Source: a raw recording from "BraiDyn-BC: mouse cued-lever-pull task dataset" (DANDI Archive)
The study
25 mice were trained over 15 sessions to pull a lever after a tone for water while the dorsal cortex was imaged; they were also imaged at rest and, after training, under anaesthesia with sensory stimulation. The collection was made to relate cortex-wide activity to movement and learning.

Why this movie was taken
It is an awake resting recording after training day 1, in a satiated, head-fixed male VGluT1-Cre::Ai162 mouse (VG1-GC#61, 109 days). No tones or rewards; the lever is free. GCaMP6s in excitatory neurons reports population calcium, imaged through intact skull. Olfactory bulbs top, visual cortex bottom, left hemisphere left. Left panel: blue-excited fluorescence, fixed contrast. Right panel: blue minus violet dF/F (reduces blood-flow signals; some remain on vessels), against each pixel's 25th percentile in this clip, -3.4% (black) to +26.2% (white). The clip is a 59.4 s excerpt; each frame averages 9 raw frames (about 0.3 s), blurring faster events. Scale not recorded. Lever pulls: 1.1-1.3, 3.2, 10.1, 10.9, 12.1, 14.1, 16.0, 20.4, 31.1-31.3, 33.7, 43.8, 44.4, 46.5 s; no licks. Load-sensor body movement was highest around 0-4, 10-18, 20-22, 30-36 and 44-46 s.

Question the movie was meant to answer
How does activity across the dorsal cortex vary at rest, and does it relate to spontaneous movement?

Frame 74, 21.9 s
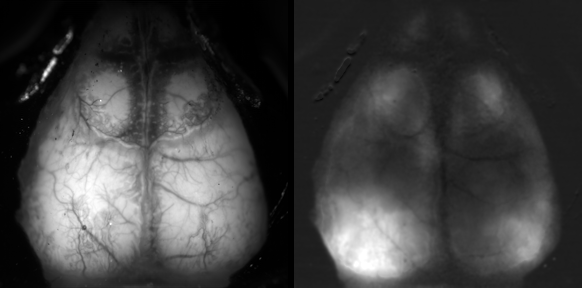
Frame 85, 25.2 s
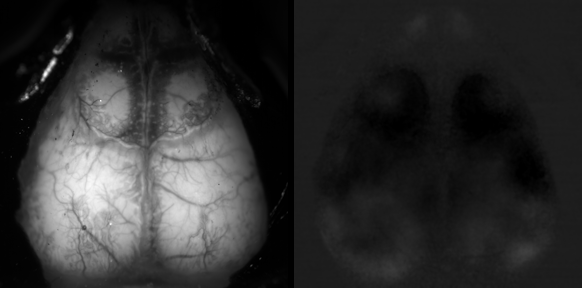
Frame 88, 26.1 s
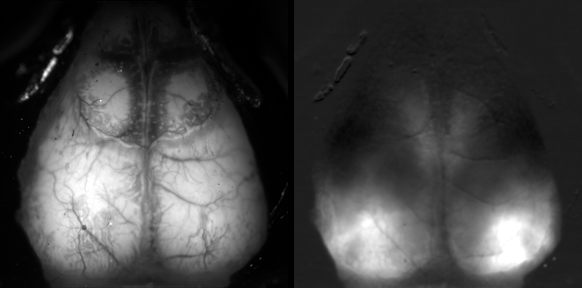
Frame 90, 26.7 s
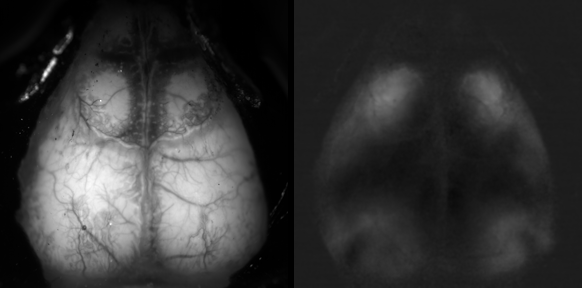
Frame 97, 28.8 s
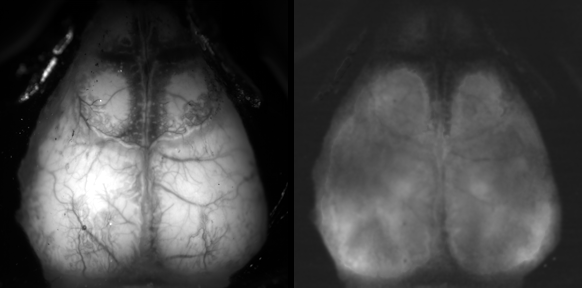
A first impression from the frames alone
Surges called movement-free coincide with tiny image shifts, so they may accompany an unrecorded micro-movement. The embossed hardware or vessel outlines appear with the surge and fade with it, repeatedly, outside the main load-sensor bouts. The notes argue that the shift is too small to create the regional signal, but its timing is itself informative: a twitch, blink, whisk, breath or postural startle may occur with each surge. The rest surges would then be movement- or arousal-linked events of a kind that lever and load averages miss, which bears directly on the movie's question. A sharp edge in a fixed object can also reveal a global registration or focus change.

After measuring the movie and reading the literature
Image-alignment software, not twitches, likely shifted the picture
The tiny picture jumps that accompany bursts of brain activity in this resting mouse are real, but they are best explained by the alignment software being pulled off target by the bright activity itself, so they are not evidence of hidden twitches.

First, what could not be tested: unregistered frames, the authors' shift vectors, the raw-rate load sensor and the videos are not available here. The shift is seen; its cause is inferred from simulation and the published method.

The first reader saw embossed hardware edges whenever the visual and frontal cortex surged, and wondered about twitches missed by lever and load averages. The shift is real at 6 of 6 listed surges. On hardware alone it reaches -0.143 px vertically at 26.1 s, with almost no sideways part, and hardware and vessels move together.

It is not good evidence of movement. The archive's frames were already motion-corrected, using the blue calcium-dependent frames alone, and the vector was applied to both colours. When the back of the brain brightens, the best whole-image match slides, so a still frame gets moved.

I built frames with no motion, only blurred brightness changes on one fixed image. Registering them predicted the vertical shift (r=0.86, slope 0.94; best circular-shift null 0.24), with the right sign in 12 of 12 episodes and at least half the size in 11 of 12. Injected pure shifts gave almost no prediction, of opposite sign. In 156 frames with still vessels, whole-image correlation reported an offset following activity (r=0.985), and a model trained on those predicted the shifted frames (r=0.88). In 22 of 22 clearly shifted frames the registration sat within 0.05 px of its own optimum while vessels did not; real rigid motion would leave at most 0.05 px. High-pass filtering removes the simulated bias.

In this clip the 11 negative episodes accompany high visual activity, whether the mouse is moving (3, 34 s) or quiet (26, 50 s); the 6 positive ones come when visual activity is lower.

Evidence against: the prediction is too small at 28.5 and 58.8 s, and sideways displacement is larger over all shifted frames, load bouts included, though not at the listed surges. In the other five clips sign is right in 113 of 119 episodes but size in only 75 of 119, and in one the unexplained part follows load (r=0.50). Some real motion may therefore add to it, especially there.

Nine-frame averaging blurs the shift but does not create it.

Whether surges accompany a whisk, blink or pupil change remains open; face, eye and body videos of day-1 rest sessions are the test. A 0.1 px shift adds about 0.7% per-pixel edge signal per channel, so vessel edges should not be read as motion or calcium. Inaccurate unfiltered one-photon registration is known (PMC9265215); only the activity-locked case in these clips was not found in print.

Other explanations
A. Unrecorded micro-movement is the main cause of the image shift (about 4%). For: shift and surge coincide; |x| over ALL shifted frames exceeds still frames (0.0056 vs 0.0025 px, p=1e-4), though that set includes the 3 s and 34 s load bouts. Against: for the listed surges alone, hardware |x| is no larger than in quiet (0.0016 vs 0.0020, p=0.23), while load bouts are (0.0047 vs 0.0020, p=3e-5) (frames autocorrelated, p indicative). Registration should have removed rigid motion; brightness predicts sign and size.
B. Small real movement adds to the biased registration (about 5% as a substantial part). For: prediction falls short at 28.5 s (-0.035 vs -0.073) and 58.8 s (-0.015 vs -0.041); the unexplained part follows load weakly here (r=0.21) and more in rec_16130913 (r=0.50). Vertical motion cannot be separated from the correction here.
C. Focus, normalisation or blood flow (about 1%). Against: one coherent translation in seven regions, including fixed hardware.
D. Surges accompany a whisk, blink, pupil or posture change that does not move the image: untested; the shift is no evidence either way.

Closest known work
PMC9265215 (opened, passages) is the nearest: for one-photon head-mounted imaging, offset deviations can be as low as about 0.1 px after high-pass filtering and can reach 1.2 px from raw frames. Same: unfiltered one-photon frames mis-register and filtering helps. Differs: blamed on blurred background and tested on an artificially shifted single frame, not on neural activity in transcranial cortex. What is left as new is only the activity-locked case in these six clips.
PMC12307678 (opened): procedure, not the bias.
PMC6342523 (CaImAn; not opened): PMC9265215 says it integrates NoRMCorre with a high-pass filter for single-photon data.
PMC13326863 (not opened; abstract opening seen): whisking co-occurs with subtle whole-body twitches; the reader's idea is plausible biology, but this does not bear on the shift.
From memory only: fMRI work on activation producing apparent motion; searches did not return it, so it is a lead and the principle may already be known.

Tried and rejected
Against or limiting my reading:
- Sign wrong in 6 of 131 episodes over six clips; sign plus half the size in only 86 of 131; rec_16130890 is worst at 9 of 25.
- Bias >0.05 px predicted but no shift: 1 of 18 frames here, 10 of 34 in rec_16130890.
- Shifts where predicted bias is small (|sim|<0.02): 0.8% of such frames here, 22-38% in rec_16130890, rec_16131062 and rec_16130946.
- |x| larger in shifted than still frames here, in rec_16130913 and rec_16130946; smaller in rec_16130757; no clear difference in two.
- Unexplained part follows load in rec_16130913 (r=0.50).
- Step size: only 1 non-zero plateau in this clip; rec_16130913's lies near -0.13 px. Rounding to 0.1 px lowered r(y) in 4 of 6 clips.
Rejected methods: undoing the shift and re-registering is partly circular; its automatic hardware mask was noisy, so vessels are used for other clips.
Averaging and excerpting: nine-frame averaging of zero-mean jitter gives 0 px, and 5 of 9 frames at -0.1 gives -0.059. So averaging blurs timing and size but does not create the shift. A 59 s excerpt cannot create it; my template is the clip mean, the authors' a time-average (of the session, presumably), which may explain size errors (inference).

